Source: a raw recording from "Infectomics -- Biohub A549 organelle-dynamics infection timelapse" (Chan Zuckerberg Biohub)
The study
Live human lung adenocarcinoma cells (A549) carrying a fluorescent reporter are filmed on the Mantis label-free and light-sheet microscope, uninfected or infected with Zika or dengue virus.

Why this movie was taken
It is one of 12 dengue fields (MOI 5; this one from well C4) in a collection comparing organelle dynamics between conditions; it was not picked for what it shows. Top panel: fluorescence, green = G3BP1 (cytosolic; gathers in stress granules), magenta = mCherry viral infection sensor. From general knowledge, not the record, such sensors are anchored in the endoplasmic reticulum and move to the nucleus when cut by the viral protease. Bottom: label-free phase, same field, one plane. 44 frames, 27.6 min apart, 4 to 23.8 h after infection (taking the archive's time as the first frame); 0.183 µm per pixel. Frame 40 is empty in the archive and shown black. Fluorescence is a projection that may not span the cells' whole depth; gamma is 0.7 with fixed contrast, and the brightest parts can saturate. Bleaching, drift and focus are uncorrected. Fields of one well can overlap.

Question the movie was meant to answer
Do the distributions of the sensor and of G3BP1, and the cells' appearance in phase, change during dengue infection, and if so when and in which cells?

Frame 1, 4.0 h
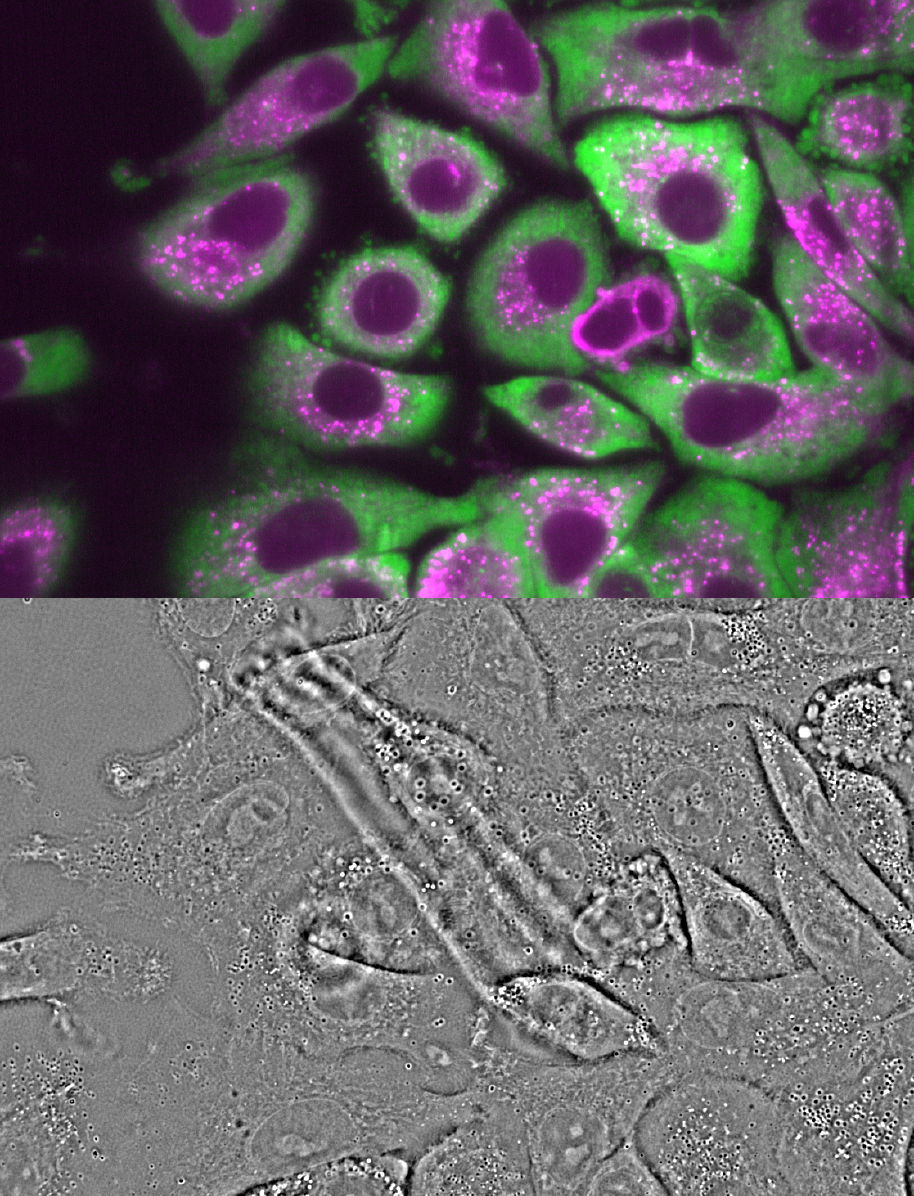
These are A549 lung epithelial cells at the free edge of a sheet, early in exposure to dengue virus. Dengue enters by endocytosis, and its RNA is translated at the ER into a polyprotein that the viral NS2B-NS3 protease helps cut. If the sensor works like others of its type, that protease frees mCherry from the ER to enter the nucleus. G3BP1 tests another response: when stress stalls translation, it condenses with untranslated mRNA into stress granules, which flaviviruses often suppress in other studies.

At 4 h most cells look unstressed: G3BP1 fills the cytoplasm smoothly, is excluded from nuclei and forms no clear granules. The sensor sits mainly in perinuclear puncta, probably lysosomes or other vesicles that retain mCherry. Nearly all nuclei also hold a faint, even sensor signal. Because it is so uniform this early, I take it as baseline rather than cleavage, so only a rise within a given cell will be informative.

Cells differ before any visible response. One small cell with two nuclear profiles has intense sensor around its nuclei, as expected for ER and nuclear envelope, but almost no G3BP1; its neighbour carries little sensor. Phase shows mostly spread cells with intact nuclei and nucleoli, although a rounded cell near the sheet's interior is already blebbing.

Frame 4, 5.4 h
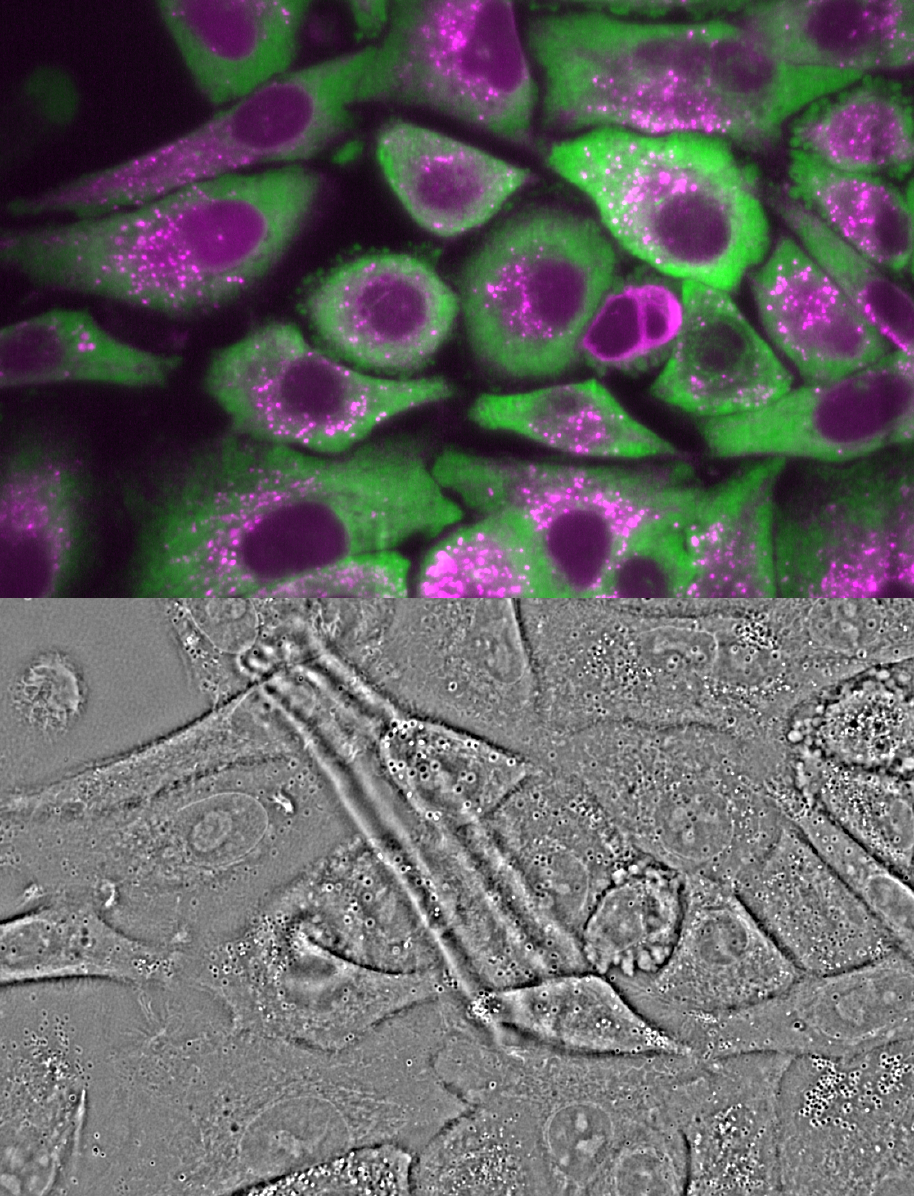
The cells are moving and reshaping, and one may already be releasing sensor. Edge cells send long processes into the free space, and one spindle cell extends well beyond its former tip, as in ordinary A549 migration. In the broad edge cell beside it, nuclear sensor climbs in each frame, to about one and a half times its 4.0 h level, while other nuclei stay level or dim slightly. The rise is small, and in another ER-anchored dengue reporter nuclear signal began only at about 8 h (PMC9640912), so a change of cell thickness or focus as this cell spreads must stay open. G3BP1 stays smooth in the cytoplasm; pale dots in the cells richest in it coincide with sensor puncta, so I do not read them as granules.

The blebbing interior cell was probably not dying: it became smooth, stretched out, then rounded and blebbed again by 5.4 h. This points to reversible actomyosin contraction, with membrane detaching from the cortex. A triangular cell likewise lost its blebs and spread. The sensor-rich cell has become more compact and keeps its blebs, but its sensor still outlines both nuclear profiles rather than filling them.

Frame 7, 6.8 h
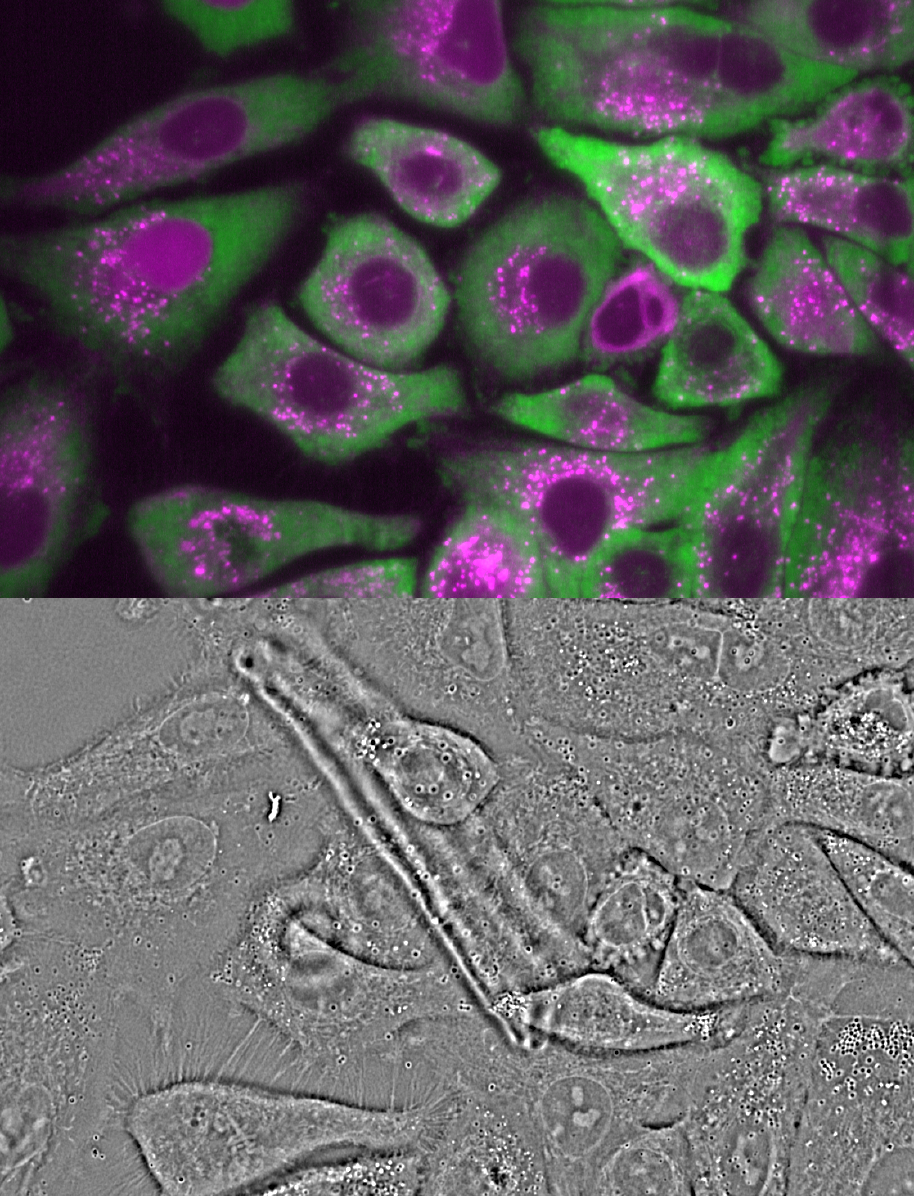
One well-spread cell at the lower edge of the sheet has entered mitosis, so at least this cell is still cycling. Its nucleus was intact at 6.3 h. By 6.8 h it has pulled in to a thick spindle shape, leaving fine retraction fibres attached to the substrate, and phase shows rod-like condensed chromosomes where its nucleus and nucleoli had been. The smooth nuclear sensor signal has given way to an irregular dark patch, presumably chromosomes excluding both reporters after nuclear envelope breakdown. That loss, and any re-import after division, says nothing about protease.

The broad edge cell facing the free space is now a real candidate for sensor cleavage: its nuclear signal, already creeping up at 5.4 h, is about twice its 4.0 h level and stands out from its neighbours', which have not risen. Its puncta persist. A change in cell thickness or focus could still contribute, so the rise must continue to be convincing.

G3BP1 remains diffuse, without granules. The sensor-rich cell still blebs, with sensor outlining both nuclear profiles.

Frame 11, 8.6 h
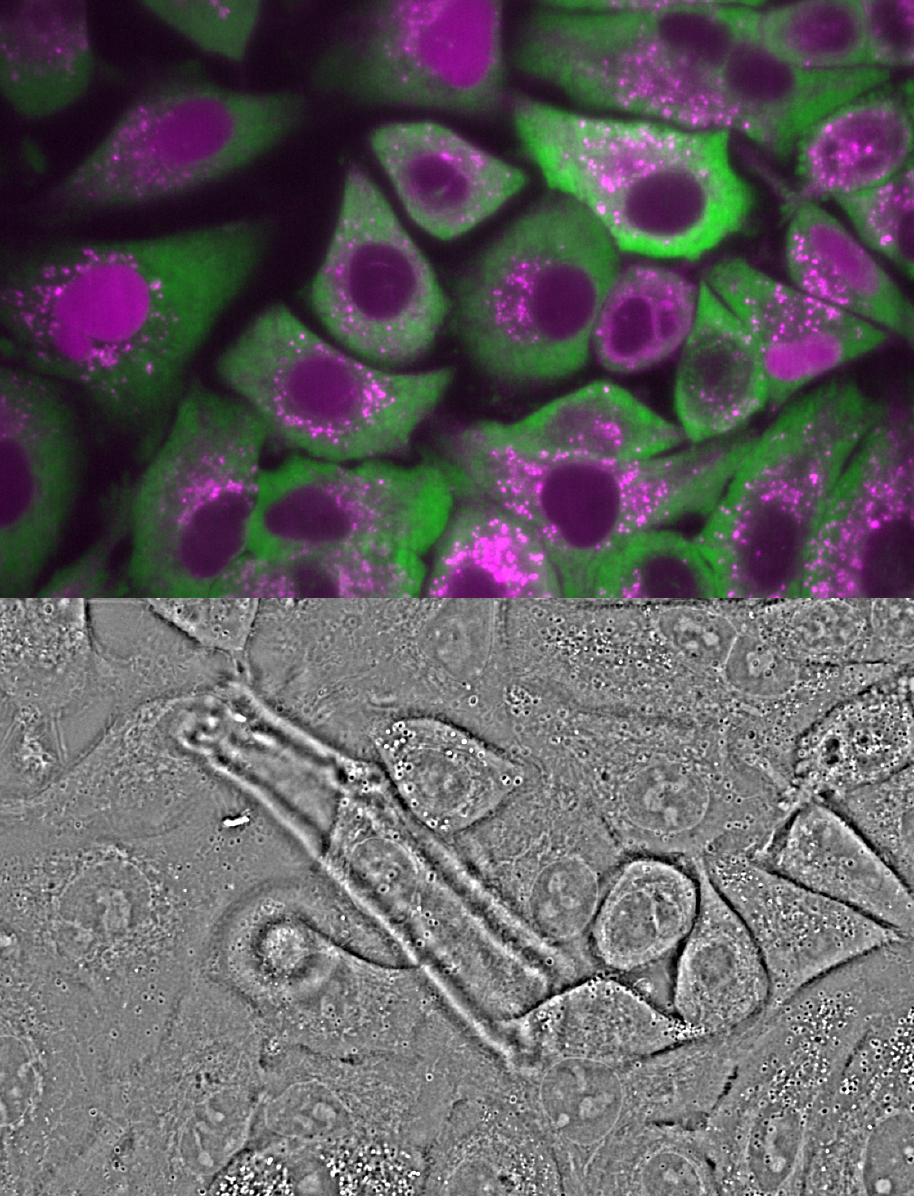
Probable sensor release now shows in several cells. The edge cell's nucleus has reached a little more than twice its 4.0 h level and holds it while the cell stays broad and spread. This strengthens the case that viral protease is releasing mCherry for nuclear import, and rounding or simple thickening is now a less likely cause. Sensor also gathers diffusely beside the nucleus among the persistent puncta, perhaps on remodelled ER. Two more cells along the free edge, the spindle cell and a broad cell beyond it, have gained about half again or more over their earlier nuclear level since about 7.7 h. An interior cell's nucleus stands out from about 7.2 h, though that nucleus is also narrowing, which could concentrate the signal. Many neighbours stay dim, so the onset is uneven, as expected if viral entry and translation differ between cells. In another ER-anchored dengue reporter, translocation likewise began at about 8 h (PMC9640912).

The mitotic cell had split into two compact daughters by 7.2 h. By 7.7 h they had respread with re-formed nuclei whose sensor signal is only baseline.

The sensor-rich cell loses its blebs by 8.6 h, and its neighbour rounds up, blebs and respreads, so blebbing is again reversible. G3BP1 remains diffuse, even in the candidate cells.

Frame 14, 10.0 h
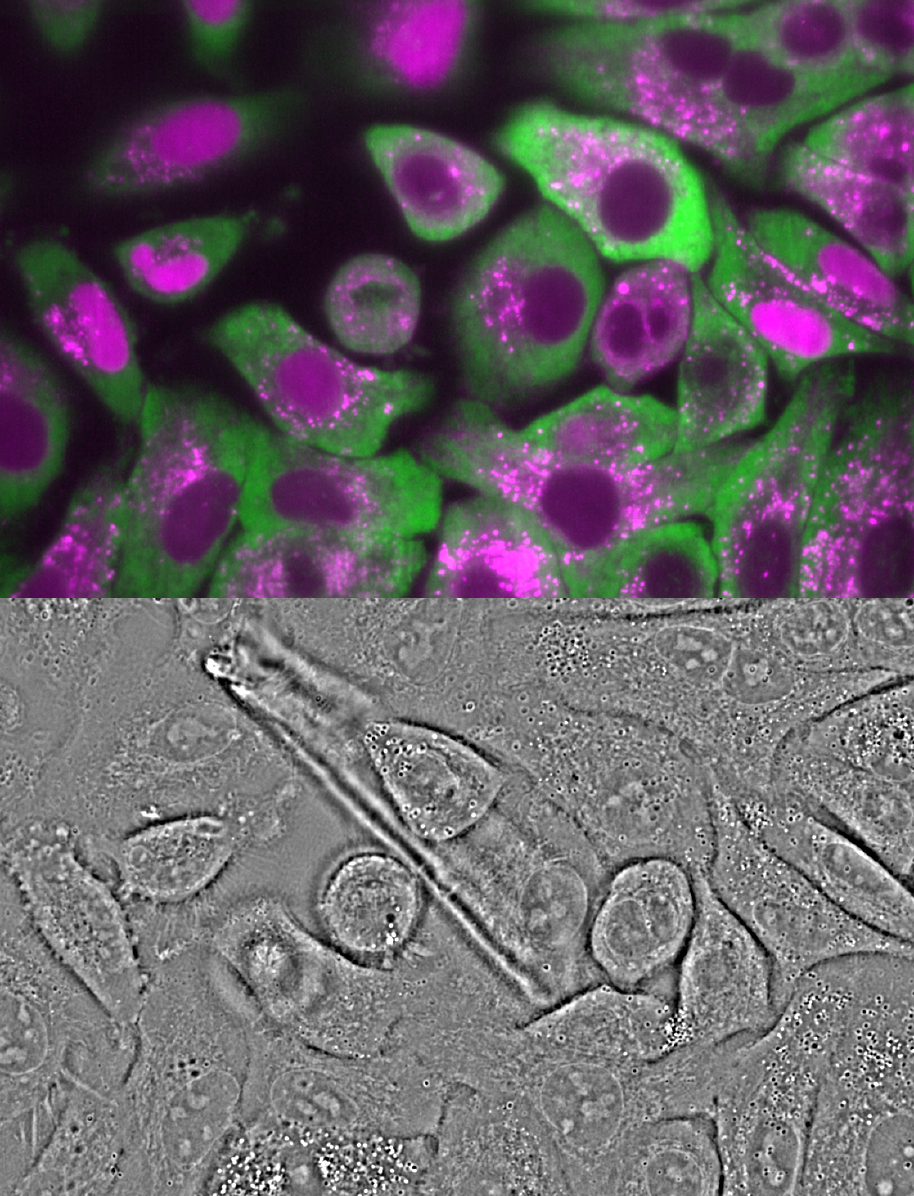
The earliest candidate for sensor cleavage has divided, and both daughters inherit its signal. This edge cell is still spread at 9.1 h; by 9.5 h it is compact and its nuclear mCherry has spread through the whole cell, as expected after nuclear envelope breakdown. At 10.0 h two daughters lie apart in its place, with mCherry already concentrated in their nuclei. The earlier dividing cell's daughters returned only to baseline, so this strong re-import points to a large soluble, import-competent pool, probably protease-released. If so, infection has not blocked division here.

The interior candidate also strengthens: its nucleus nearly doubles since 8.6 h, brightening in every frame, as does its neighbour's, more than narrowing alone would readily explain. The spindle and broad cells at the free edge now hold about three times their early nuclear signal without dividing. The teardrop-shaped cell has rounded up, and a central zone excluding both reporters suggests metaphase chromosomes.

The sensor-rich cell blebs again, then smooths, its nuclear profiles still dark. G3BP1 stays diffuse even where cleavage seems likely.

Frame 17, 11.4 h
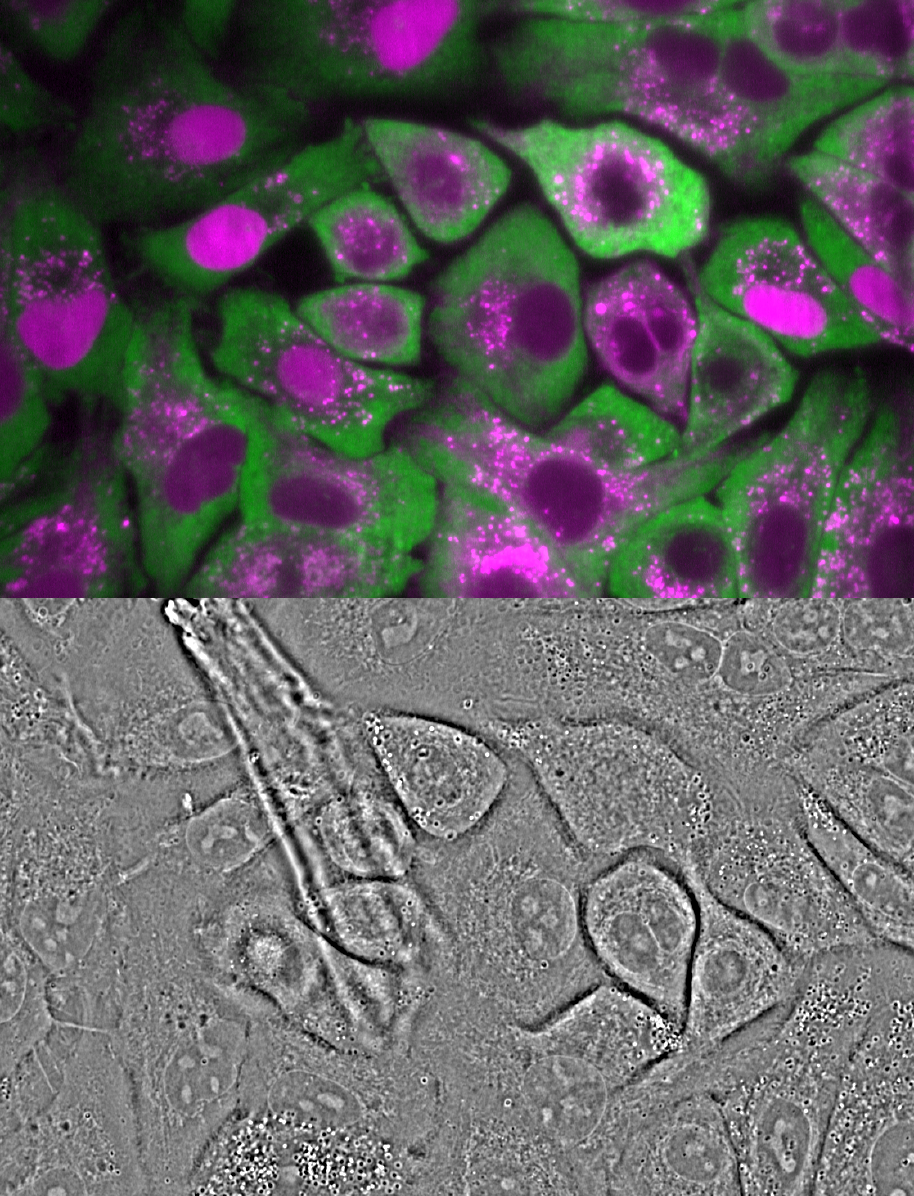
Protease-like sensor release now persists in cells that have resumed normal shapes. The candidate edge cell's daughters respread and keep intensely mCherry-filled nuclei, and one nucleus changes from indented to smoothly oval. The interior candidate has also broadened without losing its nuclear signal, so narrowing no longer explains it.

The teardrop-shaped cell provides a useful contrast. It divides by 10.4 h, confirming metaphase, but its daughters respread with only baseline nuclear sensor. Division alone therefore does not produce the strong signal.

The G3BP1-richest cell is probably entering mitosis. Its nucleus and nucleoli are clear at 10.9 h; by 11.4 h phase no longer resolves them, the dark nuclear zone is smaller and ragged, and sensor vesicles ring it.

A few tiny G3BP1 dots appear in one bright daughter at 10.4 h and are gone by 10.9 h. They could be brief granules, but one frame after division is weak evidence; G3BP1 is otherwise diffuse. The sensor-rich cell blebs at 10.9 h, then smooths again.

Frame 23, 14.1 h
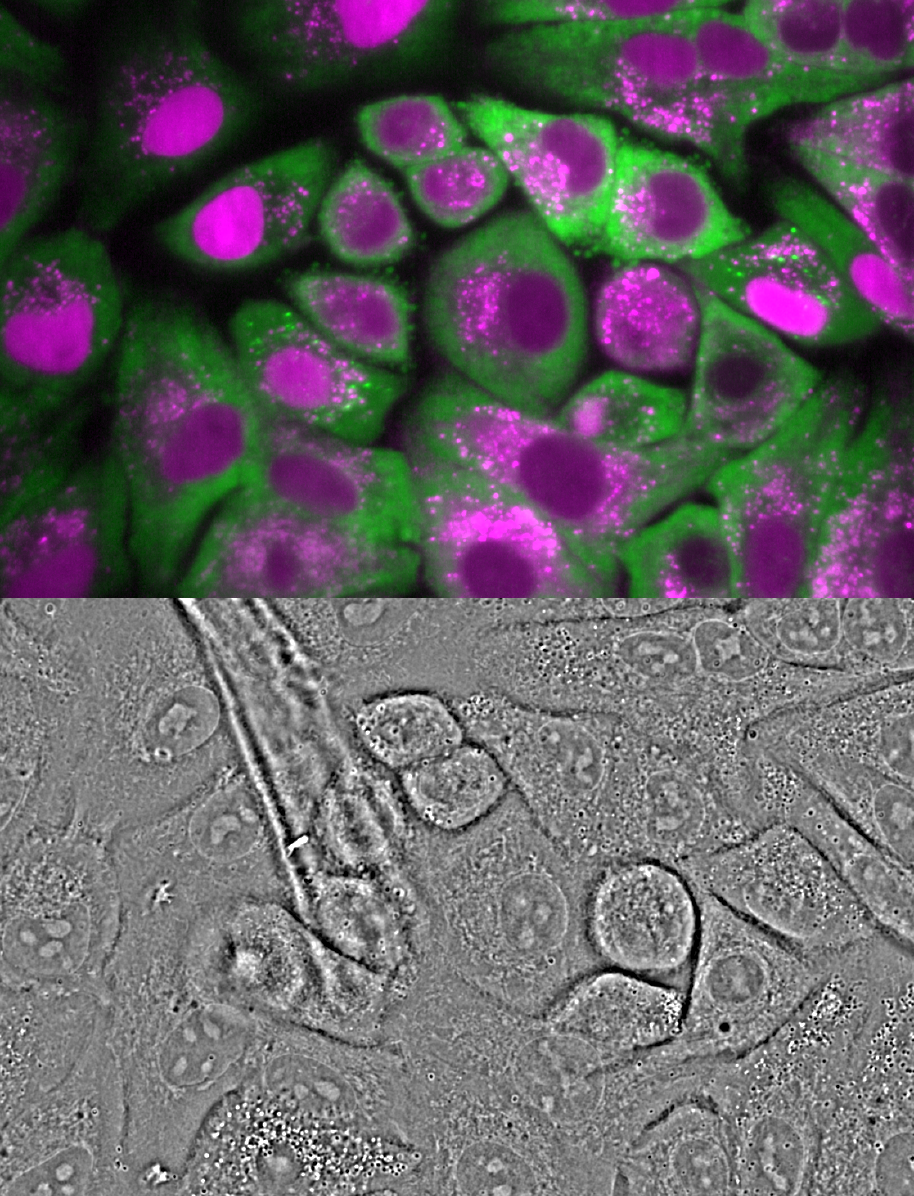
Some cells with elevated nuclear sensor now appear to assemble stress granules, the first sustained G3BP1 response. By 12.3 h bright G3BP1 dots appear in a cell whose nuclear sensor had already climbed to more than three times its early level and levelled off by 10.9 h; they persist to 14.1 h. The interior candidate, bright for longer, has none at 12.7 h but many at 13.2 h. Viral double-stranded RNA may be activating PKR, which stalls translation by phosphorylating eIF2α, but neither is imaged. The link is incomplete: the edge daughters keep bright nuclei with mostly diffuse G3BP1, so sensor release does not require granules. Flavivirus suppression of granules, if acting here, is not uniform.

The G3BP1-richest cell and a triangular neighbour both round up and divide by 12.3 h. The former's daughters bleb, then respread; both pairs regain only baseline-like nuclear sensor. The G3BP1 knobs fringing small cells are probably membrane protrusions, not granules.

The sensor-rich cell rounds fully and its dark nuclear profiles disappear from view by 14.1 h. Sensor-filled cytoplasm lying over the nucleus is the likelier reason, since phase shows no clear chromosome plate.

